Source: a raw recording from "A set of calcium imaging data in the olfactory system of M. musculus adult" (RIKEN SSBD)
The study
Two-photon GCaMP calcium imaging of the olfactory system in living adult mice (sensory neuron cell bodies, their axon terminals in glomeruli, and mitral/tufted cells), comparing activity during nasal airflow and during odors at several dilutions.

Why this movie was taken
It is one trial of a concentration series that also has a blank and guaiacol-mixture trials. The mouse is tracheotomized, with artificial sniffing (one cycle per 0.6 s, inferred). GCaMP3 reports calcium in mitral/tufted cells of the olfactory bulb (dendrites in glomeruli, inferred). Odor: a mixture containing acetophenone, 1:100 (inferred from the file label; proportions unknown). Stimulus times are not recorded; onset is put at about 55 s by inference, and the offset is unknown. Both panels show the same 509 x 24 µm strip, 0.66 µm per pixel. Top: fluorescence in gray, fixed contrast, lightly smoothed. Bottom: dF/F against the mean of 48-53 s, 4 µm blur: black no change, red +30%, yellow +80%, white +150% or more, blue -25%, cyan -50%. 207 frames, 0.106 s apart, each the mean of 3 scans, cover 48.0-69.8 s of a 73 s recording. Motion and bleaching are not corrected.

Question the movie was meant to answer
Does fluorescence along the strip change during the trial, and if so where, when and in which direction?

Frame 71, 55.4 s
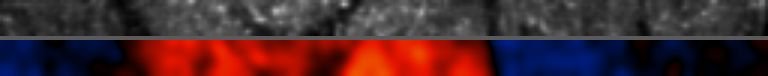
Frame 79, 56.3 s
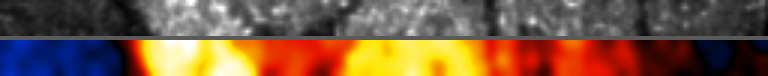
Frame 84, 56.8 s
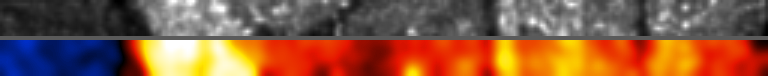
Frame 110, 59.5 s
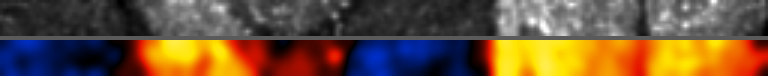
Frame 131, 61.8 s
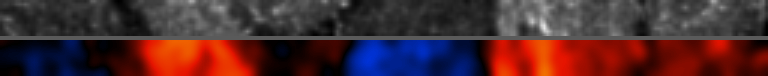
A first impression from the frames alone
An onset-only channel is excited among the first, then silenced far longer than it was excited, with its sniff rhythm gone. Seen: calcium jumps at 55.4 s and averages about 125-140% up by 55.7-55.8 s. The next sniff does not renew it. It falls below baseline from about 57.3 s and stays 10-15% low and almost pulse-free until about 66.5 s, some 5 s after the late channels collapse. Known: GCaMP3 decay alone stops at baseline, so resting activity must also be lost. Inference: the glomerulus signals odor arrival and is then shut off. Candidates are feedback inhibition of sensory terminals, lateral inhibition, or depolarization block or fatigue of strongly driven sensory neurons. The notes report the same sequence in guaiacol-mixture trials and no lasting dip in the blank, which favors a real property of this glomerulus.

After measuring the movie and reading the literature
A brief smell response followed by long silence
In a living mouse, one odor-processing unit of the brain's smell center fires strongly for about two seconds when an odor arrives, then falls below its resting level and loses its breathing rhythm in all four odor trials examined, recovering about 4 to 5 seconds later than a neighbor that is suppressed only while the odor is on; why is untested.

Untested first: the cause. These files show only postsynaptic calcium, so lost sensory input and local inhibition cannot be separated. There is no calcium-insensitive marker.

Each glomerulus collects one receptor type's axons, and its mitral and tufted cells carry the signal onward. In this tracheotomized mouse every measured channel pulses with artificial sniffs before odor. One middle glomerulus fires at odor onset and is then shut off, in 4 of 4 odor trials and 0 of 1 blank, all in one mouse and field.

In the acetophenone-mixture trial it rises at 55.4 s, peaks threefold above baseline at 55.8 s, and is below baseline from 57.9 s. At 62.2-64.6 s it lies 2.6 times deeper than its usual sniff trough, with pulses at 6% of normal against 2% off-frequency noise. It returns above baseline at 67.4 s. Three guaiacol dilutions give 2.6-2.8 times the trough depth and 3-6% pulses. The blank gives a weak response and keeps its pulses.

Processing does not create this. Drift is about 0.1 um, frames are not duplicated or clipped, and three-scan averaging keeps 95% of a sniff pulse. Four other channels pulse in the same frames. The excerpt is continuous and includes recovery; the strip is only a narrow slice of each glomerulus. GCaMP3 may hide very small pulses.

The left channel is suppressed during odor and recovers at 61.1-61.6 s; the middle one at 65.2-66.4 s. Shared lateral inhibition is therefore not enough.

Several results go against a simple fatigue story. The left channel loses tone and pulses in 4 of 4 odor trials without ever being excited, so pulse loss does not prove exhausted input. Of 15 strongly excited channel-trials only 5 are silent afterwards, 4 of them this glomerulus; without it, peak and later pulses are unrelated. Another channel peaks at +2.7 and then pulses three times normal. Silence does not shorten with dilution.

My inference is a loss of drive specific to this glomerulus. Reduced sensory input leads at about 42%, local feedback or intrinsic mitral/tufted properties 30%, other inhibition 18%.

The source paper was not found; its figures may plot this. The nearest paper I opened shows suppression of odor-excited mouse glomeruli for seconds after odor; another shows biphasic and adapting glutamate input. What remains is narrow: in one glomerulus, joint loss of tone and airflow rhythm that starts during odor and outlasts a neighbor's suppression. It is a repeatable new case of a known kind.

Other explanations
1. Intraglomerular feedback (presynaptic GABA-B, periglomerular cells) or mitral/tufted after-hyperpolarization, 30%. For: local, follows excitation. Against: must persist 3-5 s after odor; a check reports that M/T suppression during odor persists under GABA-B block. Untested here.
2. Interglomerular inhibition, possibly a slow or glomerulus-specific form, 18%. For: L shows that inhibition without excitation (or direct receptor inhibition) can abolish pulses and tone, 4 of 4 trials. Against a shared field: L recovers at 61.1-61.6 s, M at 65.2-66.4 s. R and N remain active at different times.
3. Direct receptor inhibition by a component or lingering odor, 7%. Sensory-neuron inhibition is known (cited). Against: same sequence with two mixtures, after very strong excitation.
4. Indicator undershoot or nonlinearity alone, under 3%: level goes 2.6-2.8 times below the sniff trough. Nonlinearity may still exaggerate pulse loss.
5. Motion, focus, bleaching, display, frame averaging or stopped sniffing, under 1%.

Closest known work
NEAREST OPENED: PMC13066794: in mouse M/T glomeruli after 5 s odors, ON responders are suppressed after offset and the inverted pattern persists for seconds; it favors circuit causes. Same: post-odor suppression of excited glomeruli. Left as new: in one glomerulus the suppression begins about 2 s into the odor, includes near-total loss of the airflow rhythm, and outlasts a neighbor's odor-locked suppression.
PMC8059884 (opened): glutamate onto M/T cells adapts more at higher concentration; biphasic excitation/suppression in 3.5% of pairs; suppressed M/T calcium usually goes with reduced glutamate. Same sequence; differs: 2-4 s odors, no seconds-long post-odor rhythm loss in the passages read.
PMC8474650 (opened): output adapts more than input; polarity changes across repeats. This speaks for a bulb contribution.
PMC4585128 (opened): 30 s odor reduces later responses for minutes; attributed to sensory neurons. Differs: not resting level or rhythm.
PMC7198493 (opened): depolarization silencing of sensory neurons, including mechanical responses, mainly in OMP-null mice; neurons with OMP resist it, which speaks against this mechanism in normal mice.
PMC8578712 (opened): M/T suppression persists under GABA-B block.
PMC11908152 (opened): sensitive glomeruli non-monotonic with concentration, attributed to inhibition.
PMC5719977, PMC5890244, PMC6175855, PMC7335155 (opened): less close.
PMC6666444 (Lecoq 2009, peripheral adaptation): not available; known only through citations, may be closest on cause.

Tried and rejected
Artefacts: drift, bleaching, duplicates, saturation, black clipping, averaging, lost sniffing: none explain it.
Shared lateral inhibition as sole cause: rejected by L's earlier recovery.
Claim of my first draft that silence tends to follow strong excitation: withdrawn as a general rule. 5 of 15 strongly excited channel-trials lose post-odor pulses, 4 of them M; peak versus pulse ratio -0.50 (p = 0.014, n = 24, non-independent) rests on M and becomes -0.24 (p = 0.31) without it. R supports it in 1 of 2 excited trials: post-odor pulse ratio 0.14 in Acp 1:100 but 0.63 in Gua 1:100, where pulses were under 30% only 62.4-63.1 s. N keeps pulsing in 4 of 4 and A in 4 of 4 (0.54-3.04).
Suppression lengthens with first-response size: not seen. Acp100 (peak 3.09) and Gua900 (2.34) both return above baseline near 67.3 s; Gua100 and Gua300 at 66.3 s. Trial order and rising baseline F0 confound this.
Blank F0 is about twice that of the odor movies, so F is not compared across movies. Searches ran out at a check.

